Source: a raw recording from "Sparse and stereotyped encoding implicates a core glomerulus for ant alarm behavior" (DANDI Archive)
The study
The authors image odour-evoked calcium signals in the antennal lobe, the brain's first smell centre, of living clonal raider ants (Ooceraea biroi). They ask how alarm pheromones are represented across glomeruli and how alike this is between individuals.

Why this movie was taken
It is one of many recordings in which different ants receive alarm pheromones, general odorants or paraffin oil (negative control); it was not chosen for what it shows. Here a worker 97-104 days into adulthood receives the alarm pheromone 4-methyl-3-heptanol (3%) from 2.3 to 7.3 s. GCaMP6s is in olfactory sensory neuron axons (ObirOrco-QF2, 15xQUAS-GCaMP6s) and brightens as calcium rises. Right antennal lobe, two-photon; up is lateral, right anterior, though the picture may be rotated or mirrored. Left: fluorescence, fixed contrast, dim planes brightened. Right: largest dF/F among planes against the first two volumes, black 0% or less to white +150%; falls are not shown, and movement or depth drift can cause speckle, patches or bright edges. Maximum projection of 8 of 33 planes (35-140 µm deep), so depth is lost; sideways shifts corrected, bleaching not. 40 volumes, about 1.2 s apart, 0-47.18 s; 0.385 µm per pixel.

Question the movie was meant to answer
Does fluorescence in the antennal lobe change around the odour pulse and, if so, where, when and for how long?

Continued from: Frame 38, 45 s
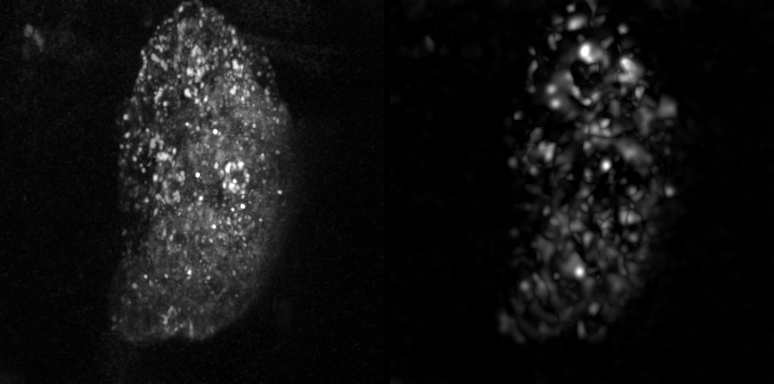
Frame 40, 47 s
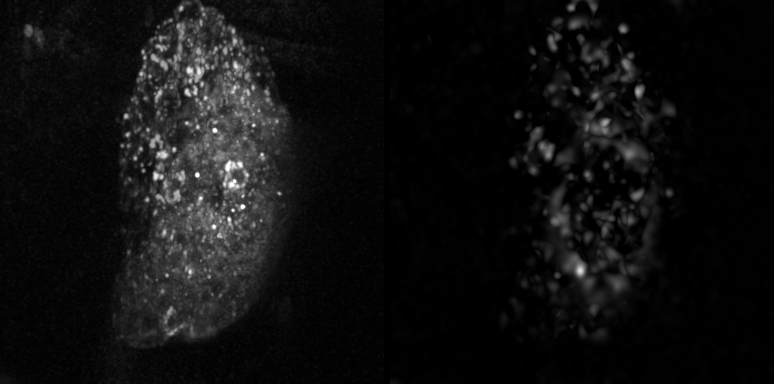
The brain most likely shifts or tilts once more as the recording ends, about 40 s after the valve closed, and the sensory axons show no clear new response to the pheromone. The body outside the lobe loses its apparent gain by 46 s, while the lateral dF/F patches hold through 46 s and collapse by 47 s. Many puncta rearrange then and a curved outline sharpens at the medial end. The compact spot beside the axon clump vanishes with the lateral patches, making the spontaneous burst considered at 45 s less likely.

The medial-half spot again behaves oppositely, dimming at 46 s and returning at 47 s. Broad, smooth bands also appear around a mottled darker centre; they probably follow tissue boundaries at a new depth rather than a set of recruited glomeruli.

The central cap and its neighbour stay near 20% even as the flecks recede, where they stood above 100% in the retreats at 22 and 23 s. Sparse central input that outlasted the odour and then faded therefore remains the best-supported response, although one moving trial cannot prove it was odour-specific.

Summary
Orco-expressing sensory neurons carry odour input from the antenna to antennal-lobe glomeruli, where GCaMP6s reports calcium in their axons. At 0 s the lobe was at baseline. From 2 s the brain probably moved repeatedly in depth, since axon puncta rearranged each time dF/F patches spread across the lobe. A small central patch brightened near 4 s, during the pulse, and faded. From 8 to 10 s, just after the valve closed, a separate cluster rose beside it: a cap or hook, a smaller neighbour, a far-side spot and a medial ring. As displacement receded at 12, 17, 22-23 and 27 s, these stood out in the same places. The neighbour peaked near 21 s, fell to half by about 34 s and to about a fifth by 46 s.

The 13 and 34 s volumes share many lateral patches, suggesting similar displacement, yet the central patch, its neighbour and the medial ring are all weaker at 34 s. The lobe's overall fluorescence is nearly flat after 20 s, so this is mostly calcium loss, not bleaching.

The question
Yes, in a few places. One small central patch rises from about 2-4 s, during the odour, and falls to under half by 7 s. The central cluster and a medial ring rise after the pulse, from about 8 s, exceed 100% at their brightest, stay high to about 29 s and largely fade by 41-47 s. The clearest evidence comes from 4, 17, 22, 23 and 27 s, when little else is bright. In another recording of this ant with the same pheromone, a central cap or hook (from about 6 s) and the medial ring appear in the same places and fade as slowly, but the early patch and the neighbour do not; the far-side spot has only a nearby counterpart. With 6-methyl-5-hepten-2-one the cap, neighbour and ring stay near zero, although the lateral patches appear. So the cap or hook and the ring are probably odour-evoked and the lobe-wide patches mostly movement. The early patch could be spontaneous. Glomerulus number remains unresolved, and no paraffin-oil trial was compared.

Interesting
1. The central input starts late and is still rising 5-13 s after the pulse. Lingering pheromone or persistent sensory firing could prolong an alarm signal; in flies some sensory axons also stay active after odour offset [PMC5960692]. I am fairly sure that it persists, but unsure of the cause. Measuring odour clearance with a photoionization detector, recording from antennal sensilla and repeating trials with oil would separate these.

2. The central patch often forms a cap or hook around a dark core, and the medial signal a ring. Active terminals may lie mainly in glomerular shells, as honeybee sensory axons do [PMC4148592], or adjacent glomeruli may overlap in projection. Confidence is moderate because shape changes with depth. Single-plane analysis after three-dimensional registration, with a synaptic counterstain, would test this.

3. The brain seems to shift between similar positions every few seconds, with similar lateral patches at 13 and 34 s and with another pheromone. Muscle activity or haemolymph pumping could drive this, perhaps as part of alarm arousal. I am fairly sure of the movement, but its link to odour is a guess. A calcium-insensitive red marker, with muscle and heartbeat recording during odour and oil, would test it.

